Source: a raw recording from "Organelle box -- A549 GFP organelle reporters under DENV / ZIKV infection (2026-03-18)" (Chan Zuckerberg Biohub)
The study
Live A549 human lung adenocarcinoma cells, each well carrying one GFP-tagged organelle marker, were imaged in 3D every 6 h on a spinning-disk confocal, in two uninfected wells, one Dengue-infected well and one Zika-infected well. The collection allows organelle appearance to be compared across conditions.

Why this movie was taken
It is one uninfected control field (well B2) of 16 control fields with this marker; it was not chosen for what it shows and may be uneventful. Left panel: GFP-tagged TOMM70, marking the mitochondrial outer membrane, as a maximum projection that may not span the whole cell depth (gamma 0.7, fixed contrast, brightest parts can saturate). Right panel: label-free phase of the same field, one plane, reconstructed from brightfield. No nuclear or infection channel is shown. There are only 4 frames, at 0, 6, 12 and 18 h after the first frame; 0.353 µm per pixel. Cells can move, divide or detach unseen between frames. Bleaching, drift and focus are not corrected. Fields of one well may overlap and are not independent replicates.

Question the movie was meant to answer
Without virus, what do the mitochondria and the cells look like over 18 h, and does anything change in their distribution, brightness, shape or number, as a baseline for the infected wells?

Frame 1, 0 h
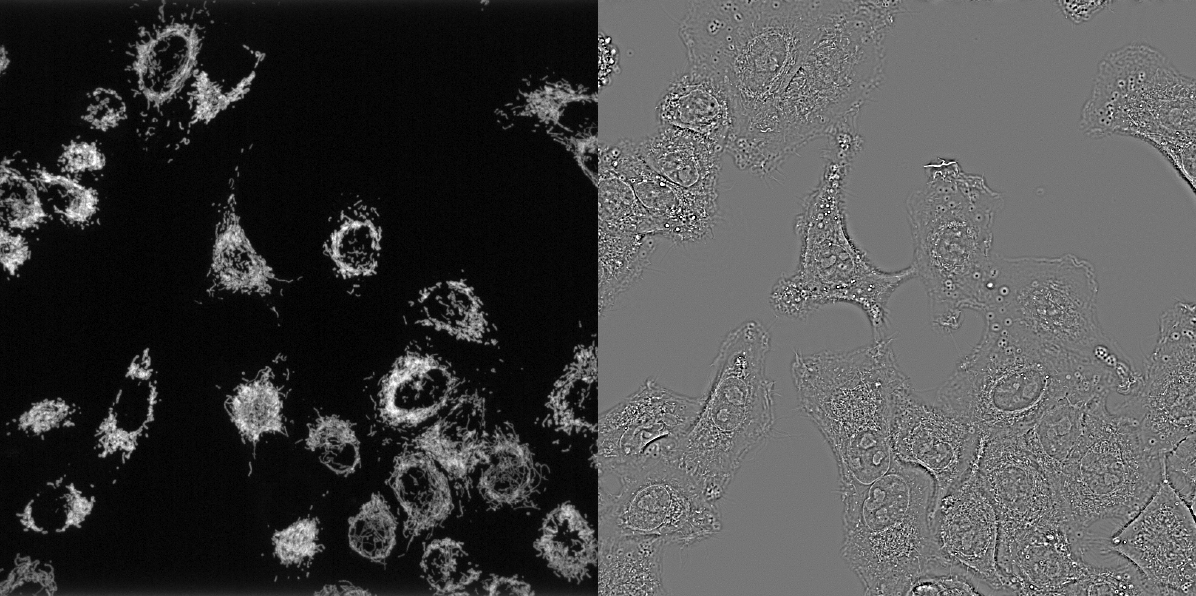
Uninfected A549 cells, an epithelial line from a lung adenocarcinoma, are maintaining their mitochondria here as a baseline for the Dengue and Zika wells. TOMM70 is an outer-membrane receptor that helps import proteins and also takes part in antiviral signalling through MAVS, so its GFP tag outlines each mitochondrion but does not report membrane potential or respiration. Mitochondria normally travel on microtubules, and fusion and fission balance their length. In other work, flaviviruses shift that balance, toward elongation or fragmentation depending on virus and cell type.

The cells are well spread, in loose islands with open space between them, with clear nuclei and nucleoli in phase. Their mitochondria gather around the nucleus and leave the thin outer cytoplasm nearly empty. Many form a ring around it, while some cells pack them into a dense mass at one side, probably near the microtubule-organizing centre. The tapering cell near the centre sends mitochondria up its long process, consistent with transport along microtubules.

Even without virus, neighbours differ: some in the crowded island hold long, fine threads, others shorter rods. They also differ in brightness, which could reflect tag expression, mitochondrial amount or cell thickness. Short mitochondria or perinuclear clustering alone therefore cannot be read as signs of infection.

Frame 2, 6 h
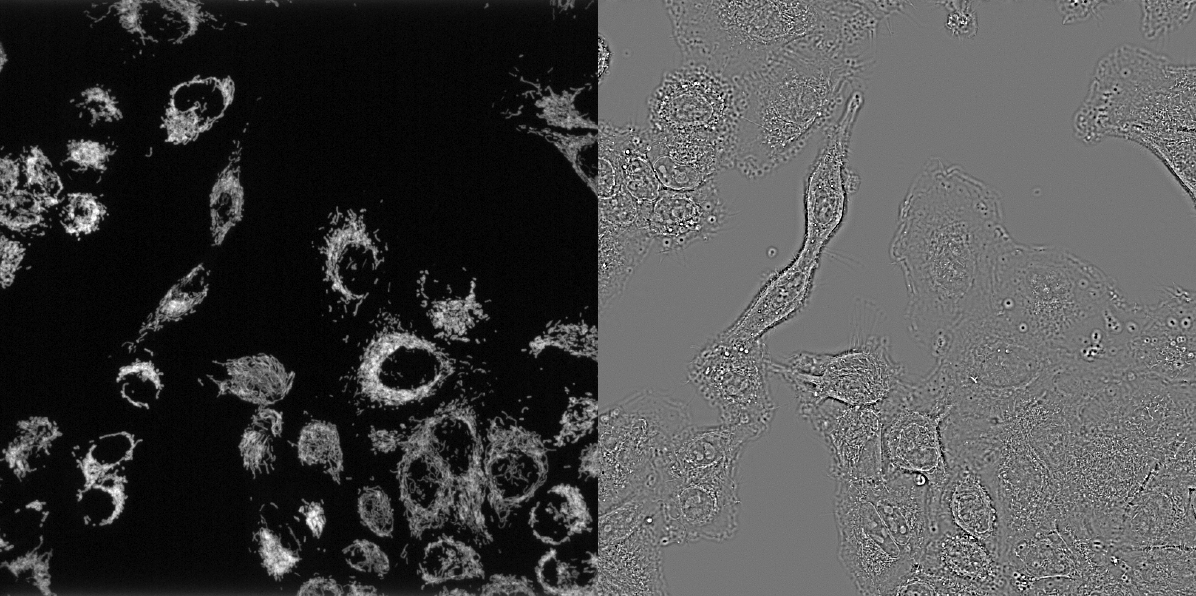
Over these 6 h several uninfected cells probably divide, and each shares its mitochondria between two daughters. Where the single tapering cell stood, two slender cells now lie end to end, joined by a thin neck, each with one nucleus and its own network. Together the two networks carry about nine-tenths of the TOMM70 signal of the earlier cell, split nearly equally, as expected if daughters inherit a mother's mitochondria. Mitosis itself fell between frames, so a neighbour moving in is not excluded.

Just below, the dense one-sided mass has been replaced by two networks, one above the other, which together hold about as much signal as it did. The upper one belongs to a compact cell with thin retraction fibres at its edge; both hold long, more nearly parallel threads, as do the slender cells. These are probably daughters that have not yet spread, with threads perhaps lined up along microtubules. The partner cell below them may have divided too, since it now shows two nuclei and two unequal mitochondrial masses, but that pair is less certain.

Elsewhere the pattern holds: mitochondria surround the nucleus, the crowded island keeps its long threads, and TOMM70 shows no clear field-wide brightness change. Network shape therefore varies with cell shape and probably division, not only with infection.

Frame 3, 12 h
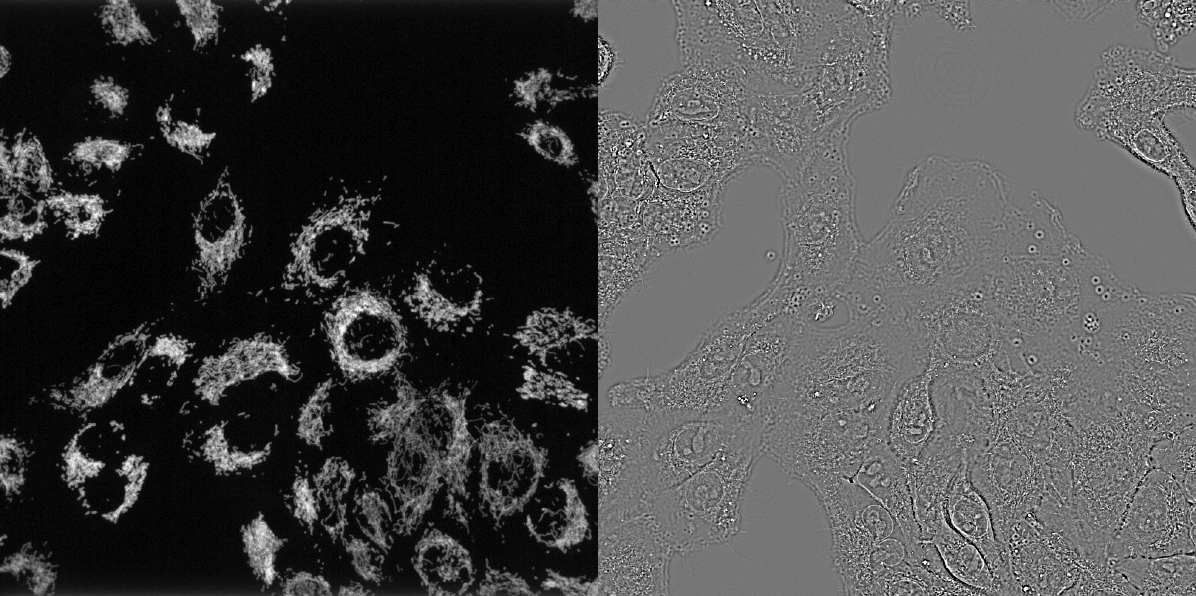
The uninfected cells are spreading and joining after the probable divisions, and their mitochondria fan out with them. The two slender cells have flattened and broadened; their networks, if these are the same cells, have moved from about 40 to about 65 µm apart. Their cytoplasm helps bridge the upper and lower islands, and new contacts close part of the gap between them. Migration and adhesion probably drive this.

The compact cell with edge fibres has also flattened. Its parallel threads have given way to a curved, tangled band, and the neighbour just below, whose threads were also aligned, now holds a crescent of shorter rods. If these are recent daughters, alignment was a brief feature of the compact state that relaxed as they spread. In other human cells, growing microtubule tips carry mitochondria outward at the end of division (PMC4538849); fission could also have shortened some threads.

Division probably continues. In the upper island, one cell with mitochondria around its nucleus has been replaced by two cells, each with a smaller mass at its outer side, though mitosis was not seen.

The bright perinuclear ring persists, and the crowded island keeps its dimmer, long threads. Mitochondria cover more of the field while their brightness holds steady, as expected from more or larger cells rather than stronger tagging.

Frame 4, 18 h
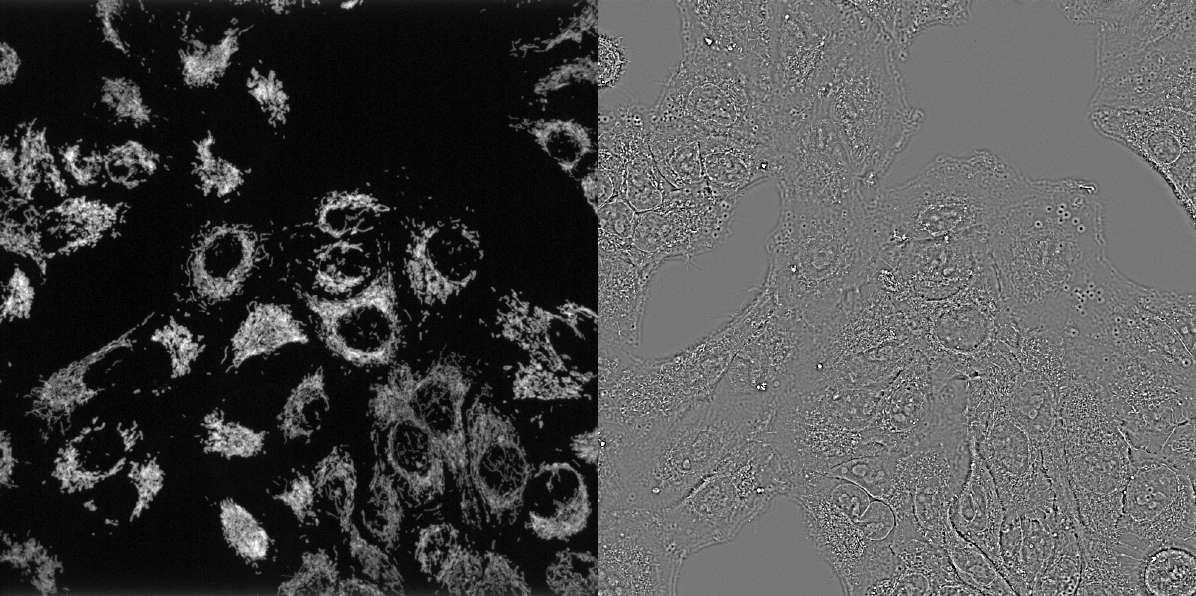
The uninfected cells are still multiplying and reshaping, and the mitochondria are divided and rearranged with them. Above the bright-ringed cell, the broad cell that held one large mitochondrial arc has probably divided. Two nuclei now sit one above the other there, each with a smaller, compact network; together these hold slightly more TOMM70 than the arc did, in roughly equal shares, as expected if daughters share the mother's mitochondria and keep growing. In the packed left-hand island, a cell that held one mitochondrial cap has likewise been replaced by two cells meeting at a straight border, each with its own network. Mitosis was not seen in either case, and neighbours could have moved in. In the lower corner a cell has rounded up in phase, still holding TOMM70 signal and trailing thin fibres, perhaps to divide, though detachment or dying would look similar.

The slender bridging cell has broadened, and its mitochondria now encircle the nucleus more evenly. A cell to its lower left draws long threads into a narrow extension, probably along microtubules.

The crowded island keeps its dimmer threads, and TOMM70 shows no clear field-wide brightness change or general fragmentation. Over 18 h, the uninfected baseline is therefore varied and dynamic: individual networks reorganize without a shared shift.

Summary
Mitochondria form a network that fusion, fission and transport along microtubules keep rearranging. TOMM70 marks its outer membrane, so it reports position and shape, not respiration. At 0 h the uninfected A549 cells lay in loose islands, with mitochondria around the nucleus and few in the thin outer cytoplasm. By 6 h two slender touching cells stood where one tapering cell had been, and two networks of more nearly parallel threads replaced the dense mass below; both pairs are probably daughters. By 12 h these cells had flattened and helped bridge the islands, their threads had become a tangled band and a crescent, and an upper-island cell had probably divided. By 18 h two more cells had probably divided, one above the bright-ringed cell and one in the left island, and a cell in the lower corner had rounded up. In these pairs the two networks together held roughly the signal of the single earlier one, which supports inheritance without proving it. Networks followed cell shape, contact and probably division, with no shared change in form.

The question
The movie answers this partly. Without virus, mitochondria stay mainly perinuclear as rings, crescents or one-sided masses, and range from short rods to long threads in all four frames. Individual networks change, but the field shows no general fragmentation, elongation or collapse. Brightness per mitochondrial area stays within about 8%, while the area covered by mitochondria rises from about 14 to 21% of the field and total TOMM70 signal by about a third. The likely reason is more cells: networks number roughly 30 at 0 h and 45 at 18 h by eye, and cells cover about two-thirds, then about 85%, of the field, although some enter or leave. Total signal in infected wells should therefore be compared per cell. Six-hour gaps hide mitosis, fusion and fission, and make cell identity uncertain. Projection and cell thickness limit comparison of brightness between cells; saturation is negligible. A single field cannot represent the well or show what infection would change.

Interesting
First, the crowded island keeps dimmer, longer threads from 0 to 18 h, with about two-thirds of the brightness of the bright-ringed cell beside it. Crowding could favour fusion, or a related clone could share this state. High TOMM70-GFP could itself shorten mitochondria, but another control field has very bright cells with long threads, which argues against a simple rule. The pattern is fairly certain, its cause unknown. Plating sorted low- and high-GFP cells at set densities, with an untagged mitochondrial stain, would separate these.

Second, threads are most parallel in the compact and slender cells at 6 h and tangled or less ordered in the band and crescent at 12 h. These cells are probably recent daughters, so alignment may mark the narrow, unspread state after division rather than a response of a settled cell. I am moderately unsure, because identity is not secure. Imaging every few minutes with a microtubule label, through division and on narrow and wide adhesive patterns, would separate shape from cell-cycle stage.

Third, small round bodies lie in the mitochondria-poor outer cytoplasm of the spread cells right of centre in all four frames. They could be macropinosomes, since KRAS-mutant cancer cells such as A549 can raise macropinocytosis (shown in other KRAS-mutant cells, PMC6265907), or lipid droplets. Their presence is fairly clear, their nature a guess. Fluorescent dextran uptake and a neutral-lipid dye would distinguish them.

